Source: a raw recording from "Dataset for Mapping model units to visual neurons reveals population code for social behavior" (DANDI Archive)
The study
Lobula columnar (LC) neurons carry visual signals from the fruit fly's optic lobe to the central brain, where each type's axons converge in one optic glomerulus. The authors combine a network model, LC silencing in courting males and calcium imaging to ask how LC types encode the sight of a female and guide courtship.

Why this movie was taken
It is one of many recordings made to measure visual responses of five LC types (LC6, LC11, LC12, LC15, LC17); the file does not name its type. A head-fixed male, 4-7 days old, on an air-supported ball sees moving spots and an animated female on a screen to its right; stimulus times are not recorded. Single-plane two-photon imaging of GCaMP6f (brighter when calcium rises) in the massed LC axon terminals, right hemisphere. Left: fluorescence; right: smoothed rise above each pixel's 25th percentile in this clip. 200 frames over 59.7 s, about 0.3 s apart, each averaging 15 raw frames; an excerpt of a longer session. Sideways motion was corrected, depth motion and bleaching were not; fine speckle is photon noise. Scale not recorded; the picture may be rotated or mirrored.

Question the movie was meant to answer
Does calcium in these terminals change during the visual session, and if so when, where and how strongly?

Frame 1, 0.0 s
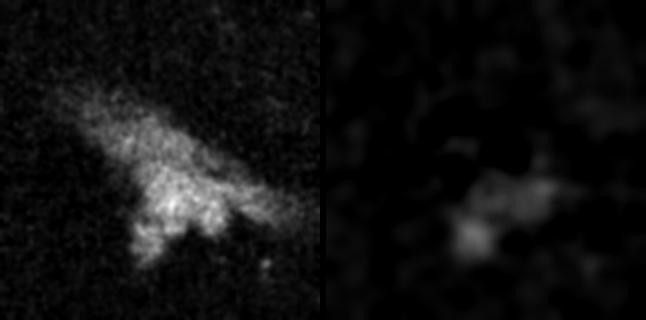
The LC neurons of a single type fill this glomerulus with their axon terminals. Each cell spreads its dendrites over a small patch of the lobula, so it watches one part of visual space. When a preferred feature crosses that patch, the cell depolarizes, voltage-gated calcium channels open in its terminals, and the calcium entry drives transmitter release onto central brain neurons. GCaMP6f reports that calcium, and because many axons are packed together here, it reports the pooled output of the population rather than single cells. The experiment asks when, where and how strongly that output changes while the male watches spots and an animated female.

The terminals are now close to rest, with a weak calcium elevation. GCaMP6f's resting fluorescence outlines a tapering arm, possibly the incoming axon bundle, which broadens into a brighter, lobed mass where terminals are probably densest. The rise above baseline is confined to this mass, strongest at the tip of one lobe and fainter across its neighbours, while most of the arm stays near baseline. This may be the tail of an earlier response or ongoing activity. Bleaching could inflate early values, but would not readily explain such a local pattern; a small depth shift could.

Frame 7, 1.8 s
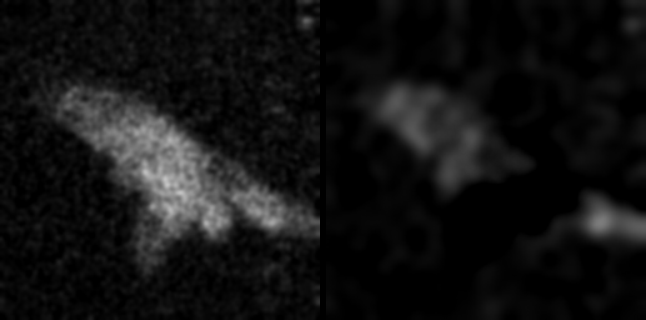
The brain has most likely shifted in depth, carrying a different slice of the glomerulus into focus, so this interval gives no clear evidence of a calcium response. Until about 0.9 s the LC terminals stay near rest: the weak rise in the lobe tip flickers from frame to frame and fades. By 1.5 s the longest lobe is dimming while the arm begins to brighten, and over the next 0.3 s step the change roughly doubles: the far end of the arm and the opposite, narrow branch brighten together while the lobes between them drop below baseline.

GCaMP6f could rise that fast, but calcium alone would not reshape the tissue. Here the arm's end gains a sharper, fuller outline, the branch extends further, and a separate spot outside the glomerulus appears as another vanishes. The male may have moved, since walking or muscle contraction can displace the brain, though his behavior is not visible. A small calcium change in the arm could be hidden underneath. The lobe-tip elevation at the start may likewise have been partly a difference in depth.

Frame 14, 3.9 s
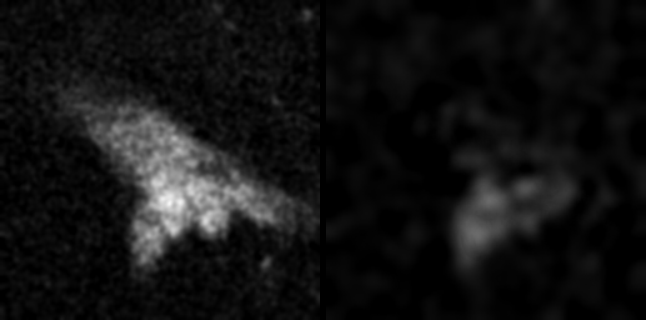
The brain is probably settling back in depth, so the brightness changes still give no clear sign of a visual response. The displaced view holds until about 2.4 s. Over the next second the arm and the narrow branch fade towards baseline, and from 3.3 to 3.9 s the lobes between them rise above it, most in the longest lobe.

The arm's fading alone could pass for GCaMP6f decay as calcium is cleared from the axons. However, its far end also loses its outline while the lobes fill out, and a small spot appears outside the glomerulus below the branch, as expected when a different slice enters focus. The return takes about 1.5 s, longer than the roughly 0.6 s displacement, which would suit tissue relaxing after a brief movement.

The lobe elevation now resembles the pattern at 0.0 s, which strengthens the suspicion that the earlier one was partly depth. Some terminals in the lobes may also be taking up calcium, but one plane cannot separate the two.

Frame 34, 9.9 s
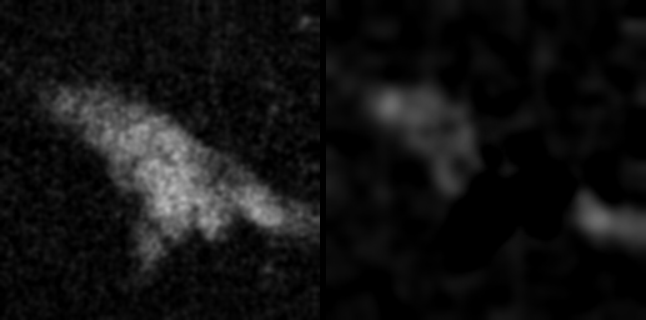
The LC terminals now give the first convincing calcium response of the clip, and it is large and sustained. At 4.5 s discrete spots light up in several lobes; the rise peaks near 5.7 s, with the strongest spot at the base of the longest lobe, reaches into the arm and branch, and lasts until 6.6 s. The slice stays put, so a depth shift does not explain it.

The background of the whole field drops abruptly during exactly the first part of this response, from 4.5 to 6.3 s. The display contrast is fixed, so either the detector offset changed or, more likely, stray light from the male's screen dimmed. In two other flies of this dataset similar drops also coincide with terminal responses, which makes visual drive by a darkening or dark object probable here. LC6, one candidate type, responds to darkening as well as to looming (PMC7744102). The lost background also lowers the measured rise, so the true response is larger than it looks.

The signal falls sharply between 6.6 and 6.9 s, just after the background returns, compatible with calcium clearance. A weak second rise from 8.1 to 8.7 s, with the slice unchanged, may be a few axons firing again. From 9.6 s the arm and branch brighten and the lobes fall: the brain has probably shifted again.

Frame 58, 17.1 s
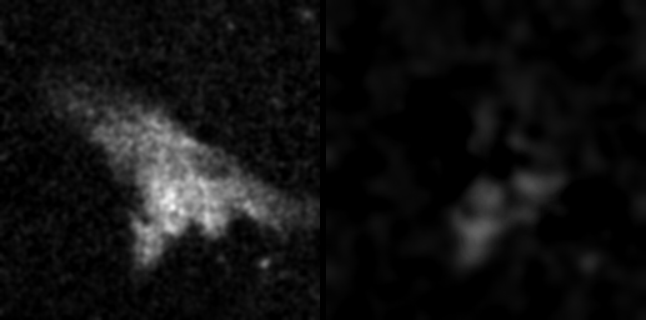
The brain swings out of the original depth and back again, so the LC terminals give no clear visual response here. The displaced slice holds until at least 11.1 s, with arm and narrow branch elevated and the lobes below baseline. By 12.3 s this pattern has collapsed to near baseline throughout, and the spot below the branch has returned. From 13.5 s the lobes rise weakly while the arm's far end fades; by 17.1 s parts of the arm and branch lie below baseline, the reverse of the displaced state.

This repeats the sequence of 1.8 to 3.9 s, which favors a recurring, reversible movement. Other workers immobilize the proboscis of head-fixed flies to minimize head motion from muscle contractions (PMC8846588), so such contractions are a plausible cause, but none is visible here.

Within the lobes, the strongest patches shift, and at 17.1 s the elevation spans the longest lobe, its base and a neighboring patch. A few axons may be weakly active, but these changes remain smaller than the response around 6 s and cannot be separated from depth.

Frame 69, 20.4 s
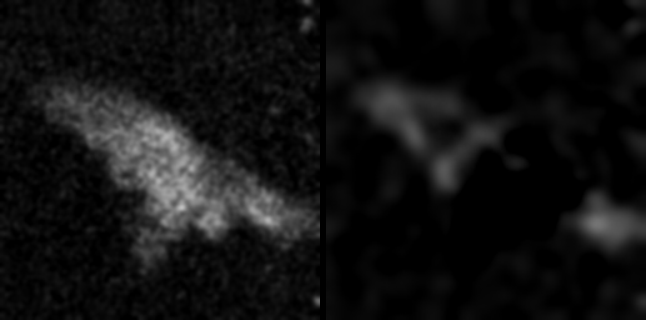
The brain has probably moved in depth for a third time, so the LC terminals again show no clear visual response. At 17.7 s the rise tightens onto the base of the longest lobe, then weakens by 18.3 s. A few boutons may have taken up calcium there, but the change is brief and small, and the spot below the branch dims and recovers alongside it, so slight motion could also explain it.

Between 18.3 and 18.6 s, one frame step, the lobes drop below baseline while the arm and narrow branch rise, and the spot below the branch disappears. Calcium clearance could dim the lobes, but not remove that spot or bring up others at the edge of the field by 20.4 s.

Unlike at 1.8 s, the displacement then seems to grow instead of relaxing: the longest lobe thins while the arm's end and branch strengthen until 20.4 s. Some calcium entry in the branch's axons could add to this, but one plane cannot show it.

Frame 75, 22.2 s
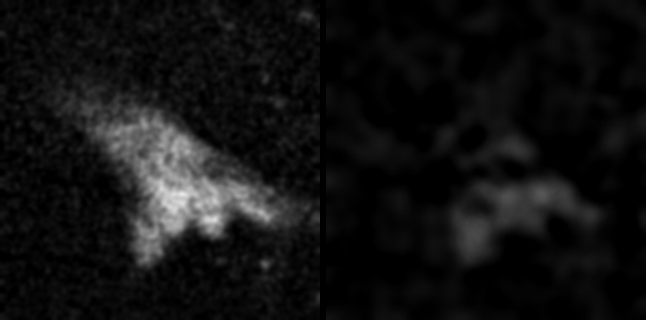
The brain settles back toward its original depth, and at the end some LC terminals may begin to take up calcium. Between 20.7 and 21.6 s the arm's far end and the narrow branch lose their elevation, while the longest lobe fills out and the spot below the branch returns. Falling calcium could dim the axons, but would not restore that spot. The third displacement therefore also reverses, over about a second, as expected of tissue relaxing after a movement.

By 21.9 s the terminals are near baseline almost throughout. In the next 0.3 s step a band rises from the tip of the longest lobe across the neighboring lobes to the base of the branch, with a separate weak patch in the body above. The lobes' outline and the spot barely change, and GCaMP6f can rise this fast, so a few axons have possibly become active. However, the arm's end still fades slightly, and the lobes also rose late in earlier returns. With only one elevated frame, further settling remains an alternative.

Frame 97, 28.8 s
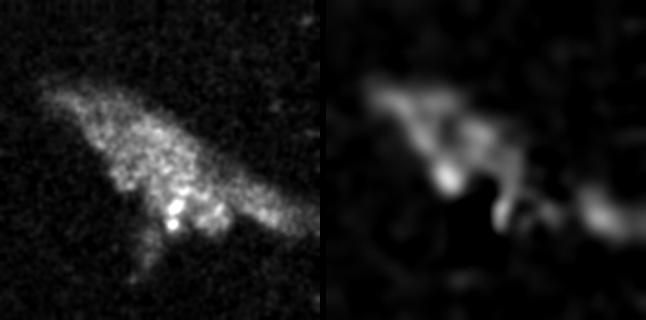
The LC terminals stay near rest for about five seconds, then some axons probably take up calcium just as the brain moves in depth for a fourth time. The band at 22.2 s is largely gone by 23.4 s, so any calcium entry there was brief. Until 27.6 s only the tip of the longest lobe and changing neighboring patches remain weakly elevated, while the glomerulus keeps its outline. The tip's persistence fits a baseline lowered by the displaced frames, in which this lobe leaves focus, better than sustained firing.

Between 27.6 and 28.8 s the longest lobe thins and drops below baseline, the spot below the branch vanishes, and the arm and branch strengthen, as in the earlier displacements. Depth does not explain everything, however. A patch on the arm's flank becomes about 1.7 times as bright as in the earlier displaced slices, and the arm itself also exceeds them, although the longest lobe is no dimmer than it was then.

Compact, very bright spots appear at the base of the longest lobe from 28.5 s, which none of the earlier displaced slices showed. They are probably boutons filled with calcium, with the flank and arm containing further active axons or terminals.

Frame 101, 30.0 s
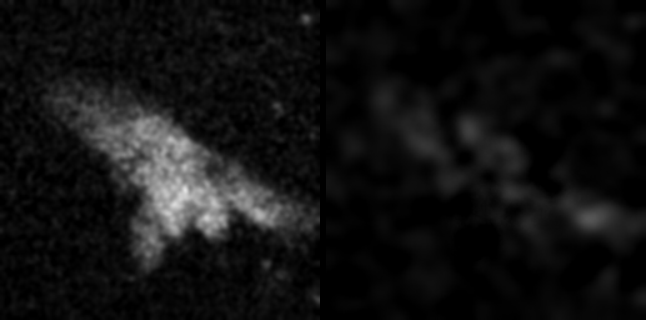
The active axons clear most of their calcium while the brain is still displaced, and only then does the brain settle, leaving the LC terminals near baseline by 30.0 s. Between 28.8 and 29.1 s the bright patch on the arm's flank and the two spots at the lobe's base dim together, and the lobe response falls by about half. Over the same step the longest lobe stays thin and the branch stays strong, so the slice has hardly changed. By 29.4 s only one faint spot remains, still within the displaced view, and none stands out at 29.7 s. Loss of focus therefore cannot account for the early fading; calcium clearance and GCaMP6f decay fit better.

Settling follows from 29.7 s. The arm and branch fade, the longest lobe fills out to its tip, and the spot below the branch is returning by 30.0 s. Calcium clearance could dim the arm, but would not rebuild that lobe. Only the narrow branch keeps a weak elevation, probably because settling is incomplete.

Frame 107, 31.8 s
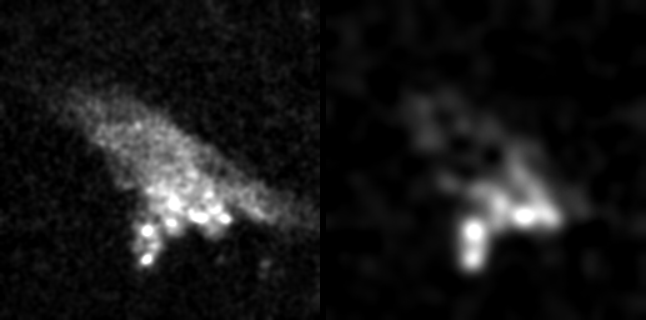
A subset of LC axons now probably takes up a large calcium load, approaching the response near 6 s. From 30.3 to 31.2 s the terminals stay near baseline as the narrow branch finishes settling. A weak rise spans the longest lobe and its neighbors at 31.5 s, little above the earlier flicker. Within the next 0.3 s, compact spots light up along the longest lobe and across the margins of its neighbors.

The spots are probably boutons, where calcium channels concentrate, and the fainter bands running from them into the body may be their parent axons. Much of the arm and branch changes little, so only some of the population seems to be driven, possibly by a visual feature. The brightest spots lie along the longest lobe and in the farther neighbors, whereas near 6 s they lay at the longest lobe's base, so a largely different set of axons is active. The longest lobe keeps its width and the spot below the branch stays visible, so depth motion contributes little. Unlike near 6 s, the background of the field does not change, and nothing here marks a stimulus.

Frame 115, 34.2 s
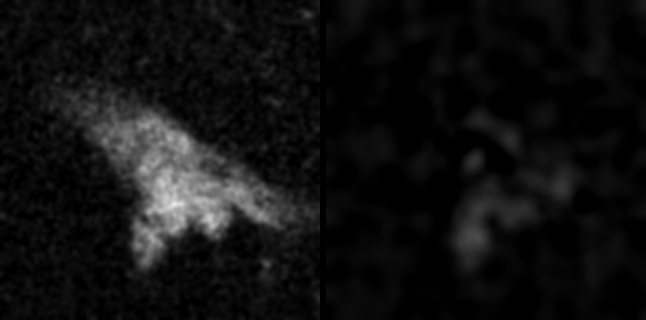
The LC terminals peak at 32.1 s with a response about as strong as the one near 6 s, then clear most of it in about 1.2 s. At the peak, more boutons light up across the lobes beside the longest one, and weaker bands extend through the body and along the arm, so the driven set of axons is probably wider than it looked at 31.8 s. The spots saturate the display, hiding their relative strengths.

The decline is not smooth. By 32.4 s the rise has lost more than a third of its strength, then holds to 32.7 s while boutons in the longest lobe and its farther neighbors stay bright, so their axons probably fired longer or fired again. By 33.0 s these boutons have roughly halved, and by 33.3 s little is left, a pace that suits calcium extrusion and GCaMP6f decay.

The longest lobe keeps its width throughout, so the boutons fade in place within an unchanged slice, which favors calcium over depth. The diffuse lobe elevation at 33.6 to 33.9 s, near rest by 34.2 s, may be residual calcium or depth.

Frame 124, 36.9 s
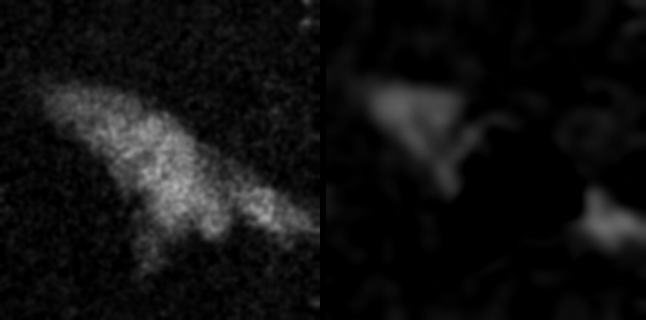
The LC terminals stay near rest with at most a small calcium rise, and then the brain probably moves in depth for a fifth time. From 34.2 to 35.4 s the weak elevation in the longest lobe strengthens slightly and joins a band across its neighbors to the branch base, then fades until 36.6 s. A few axons may be weakly active. However, no compact boutons light up as at 32.1 s, and the arm's far end looks fainter at 35.4 s, so slow depth drift could do the same.

Between 36.6 and 36.9 s the longest lobe thins, the spot below the branch vanishes, and the arm's end and the branch fill out and rise together. This abrupt, opposite change repeats the earlier displacements and suits a brief movement of the animal. No bright spots appear at the base of the longest lobe this time, which slightly favors calcium-filled boutons at 28.8 s, although the two slices may differ.

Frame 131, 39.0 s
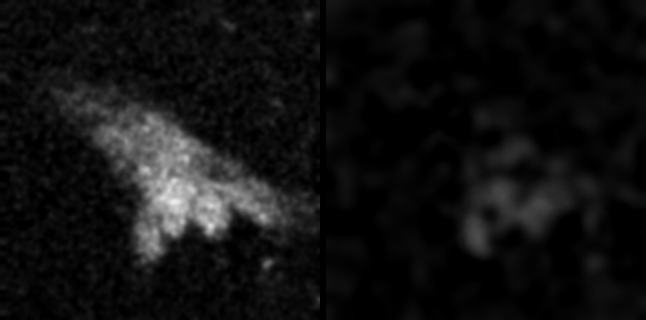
The brain probably moves in depth twice in quick succession, so the LC terminals again give no clear calcium response. The displaced slice holds through 37.2 s and weakens at 37.5 s. By 37.8 s the arm has faded nearly to baseline, the longest lobe is partly filled out and the spot below the branch is faintly visible. At 38.4 s the arm and branch are elevated again and the lobes lie below baseline. This reversal suits a renewed movement, such as repeated muscle contraction, better than the passive settling seen earlier.

A patch on the body's flank, above the base of the longest lobe, brightens at nearly the same place in both displaced phases and is almost gone between them, as expected of tissue passing through focus.

Between 38.7 and 39.0 s the arm and branch fall while the longest lobe and its neighbors rise. A few axons may be taking up calcium, but the spot below the branch sharpens in the same step, so the returning slice explains most of this rise.

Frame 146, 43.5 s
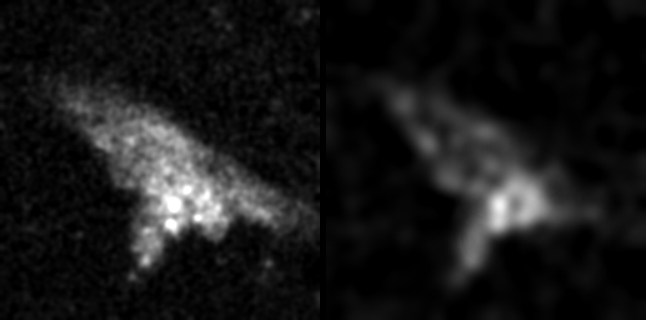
A subset of LC axons probably takes up a large calcium load again after more than three seconds near rest. Until 42.9 s the terminals show only weak, shifting elevations. The largest, at 41.4 s, sits in the longest lobe with a faint band toward the branch base, and has mostly faded by 42.0 s. A few boutons may have fired there, but the spot below the branch brightens too, so depth could contribute.

At 43.2 s, within one step, compact boutons light up at the base of the longest lobe and in the neighboring lobes, with weaker spots to the longest lobe's tip, and they are as bright at 43.5 s. Most of them lie where boutons shone at 32 s, so largely the same axons are active, but the longest lobe's own boutons contribute less. A partly different stimulus could do this, although no obvious retinotopic map has been found in the LC6 glomerulus (PMC7744102).

The arm rises too, mainly along its flanks. The longest lobe keeps its width and the spot below the branch persists, so the slice has hardly moved; earlier displacements lowered this lobe, and here it rises, which favors calcium. The response reaches about 60% of the peak at 32 s.

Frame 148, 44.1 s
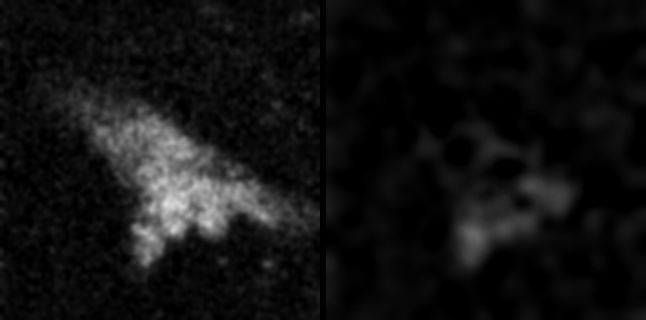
The driven LC axons lose about two thirds of their calcium signal within one 0.3 s step, so this response ends faster than the one at 32 s, which took about a second. By 43.8 s only one bouton at the base of the longest lobe still stands out, above a weak rise in the lobes. By 44.1 s no compact bouton remains. Firing has probably stopped, leaving pumps and exchangers to clear the terminals.

GCaMP6f can decay this fast, and depth motion contributes little: the longest lobe keeps nearly the same width through the fall, and the spot below the branch stays visible, whereas a full displacement erases it. The bouton that outlasts the others lies in the same slice, so its axon probably fired longer or took up more calcium.

By 44.1 s the arm's end has also faded to rest. The weak elevation left in the longest lobe, its neighbors' margins and the branch base may be residual calcium or a small amount of settling.

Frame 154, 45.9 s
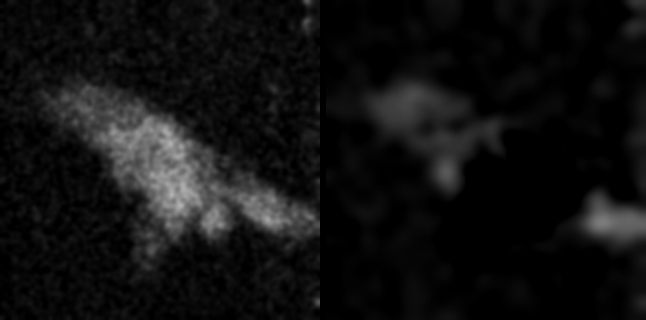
The LC terminals stay near rest for about a second, and then the brain probably moves in depth again, so there is no clear visual response. Until 45.0 s only a weak, shifting elevation remains in the longest lobe and its neighbors. It outlasts the rapid loss of calcium signal at 44 s and shows no steady decline, so it probably reflects the baseline lowered by displaced frames more than residual calcium.

By 45.3 s this elevation has shrunk and the arm rises faintly. At 45.6 s the lobes drop below baseline and the spot below the branch vanishes; by 45.9 s the longest lobe has thinned further, the arm's end and branch have strengthened, and other spots appear at the edge of the field. The displacement thus builds over several frames, as at 20.4 s, perhaps during a sustained muscle contraction.

The patch on the body's flank brightens again much as in the displaced phases at 37 to 38 s, which strengthens its reading as tissue entering focus. Calcium entry in the branch could add to its rise, but cannot be separated.

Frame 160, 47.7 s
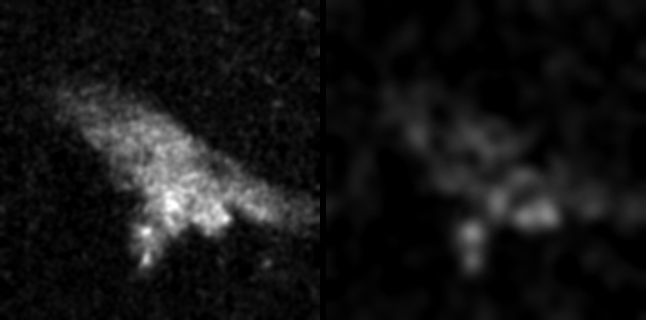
Some LC axons probably take up calcium in two overlapping bouts while the brain returns from its displaced depth. Through 46.5 s the lobes stay below baseline and the branch elevated. At 46.8 s compact spots light up at the base of the longest lobe, and by 47.1 s more join in the neighboring lobes, with a broader rise through the body and arm. The longest lobe is still thin and the spot below the branch absent, so the original slice has not simply returned. The arm's flank and body also exceed their brightness in slices displaced just as far, so calcium-filled boutons and axons are likelier. The pattern closely resembles the one at 28.8 s.

By 47.4 s nearly half of this rise is gone, at a pace GCaMP6f decay allows. At 47.7 s other boutons brighten along the longest lobe and in its neighbor, suggesting that partly different axons are now active. The spot below the branch has returned, so settling adds to this second rise, but earlier returns mostly gave diffuse elevations, not compact spots.

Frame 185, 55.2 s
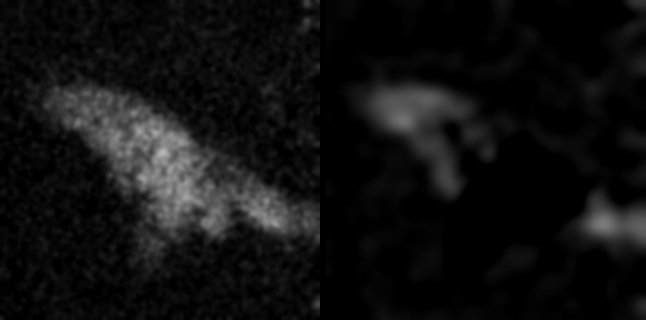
The active LC axons fall back toward rest and stay there for more than six seconds, until the brain probably moves in depth again. By 48.9 s the boutons that stood out at 47.7 s no longer do, although the longest lobe stays filled out and the spot below the branch remains visible. The tissue slice therefore changed little while the signal fell, which strengthens the case for calcium entry at 47.7 s followed by clearance.

From 50.1 to 54.0 s only a weak elevation remains, mostly in the longest lobe, with changing patches toward the branch base. A few axons may be active, but a baseline lowered by displaced frames explains its persistence better. No compact boutons light up in any frame between 48.6 and 54.6 s, so the population's output is quiet rather than merely undersampled, apart from events too brief for 0.3 s averages.

By 55.2 s the longest lobe has nearly disappeared, the spot below the branch is gone, and the arm's end, the body's flank and the branch rise together. This repeats the earlier displacements, so it gives no clear evidence of visual drive.

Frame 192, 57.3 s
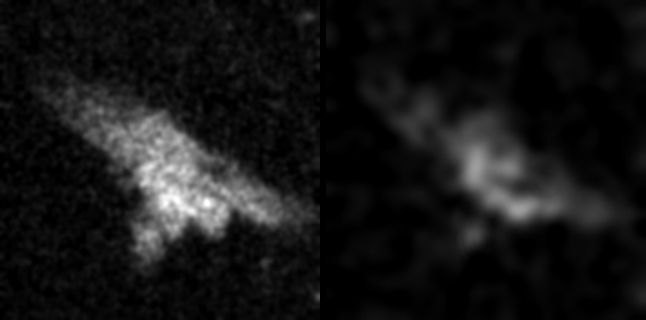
A subset of LC axons probably takes up calcium at 57.3 s, after the brain moves in depth twice. The displaced slice holds through 55.5 s. By 55.8 s the longest lobe has partly filled out, the spot below the branch is back and the arm has faded. At 56.4 to 56.7 s the lobe thins again and falls below baseline while the arm and branch rise. This quick reversal resembles 37 to 38 s and suits a repeated movement of the animal.

Between the two movements, at 55.8 to 56.1 s, the body and the inner margins of the neighboring lobes rise weakly, more than in earlier slices displaced equally far, so a few axons may already be active.

By 57.0 s the brain is settling and the lobes are still near or below baseline. One 0.3 s step later, strong patches appear in the body, at the base of the longest lobe and along its neighbors, in much the same places as the weak rise at 55.8 s. Settling continues in that step, but earlier returns mainly lifted the longest lobe, which here has just a faint patch. That favors calcium entry, possibly visually driven. The body takes a larger share than in the earlier bouts, so a different set of axons is probably involved.

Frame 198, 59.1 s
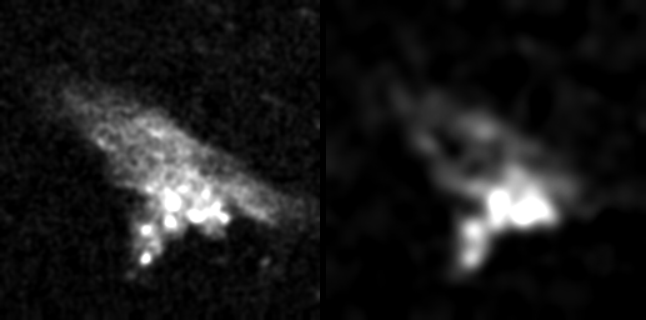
A subset of LC axons now probably takes up one of the largest calcium loads of the clip, after the weaker response at 57.3 s fades. At 57.6 s a row of compact boutons stands out where the lobes join the body, which supports calcium entry at 57.3 s. The row dims by 57.9 s, less than half of the rise is left at 58.2 s, and almost none at 58.5 s. The brain is still settling slightly over this time, but that would raise the lobes, so clearance fits better than a depth shift.

The terminals are near rest at 58.5 s. At 58.8 s a diffuse rise spans the longest lobe and its neighbors, which alone could be settling. Within the next 0.3 s, boutons light up at that lobe's base, along it to the tip and most densely in the neighboring lobes, while the arm and body change far less. The spot below the branch remains visible, so any depth motion is small. This pattern closely resembles those near 32 and 43.5 s, suggesting that overlapping sets of axons are repeatedly driven, possibly by a recurring visual feature; it resembles the response near 6 s much less.

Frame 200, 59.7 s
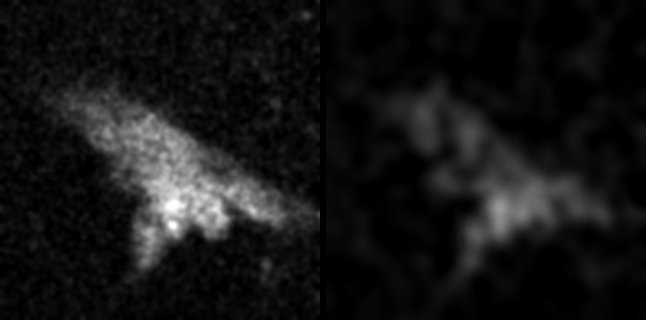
The driven LC axons hold their calcium through 59.4 s and lose about half of it in the last 0.3 s, so the clip ends while the response is still decaying. Between 59.1 and 59.4 s boutons along the longest lobe and in its farther neighbors dim somewhat, while those at the longest lobe's base stay bright and the body, arm and branch rise further. Calcium may be spreading into the parent axons, or more axons may be joining. By 59.7 s two spots at the lobe's base still stand out above a broad weak rise, possibly because their axons fired longer or took up more calcium. The slice stays essentially unchanged, so clearance and GCaMP6f decay explain the fall better than loss of focus.

Across the clip, the population's calcium output therefore probably does change, in bouts strongest in lobe boutons near 6, 32, 43.5 and 59 s. The first coincides with a drop in the background light of the field, which makes visual drive probable there; for the others, without stimulus times, it remains unproven.

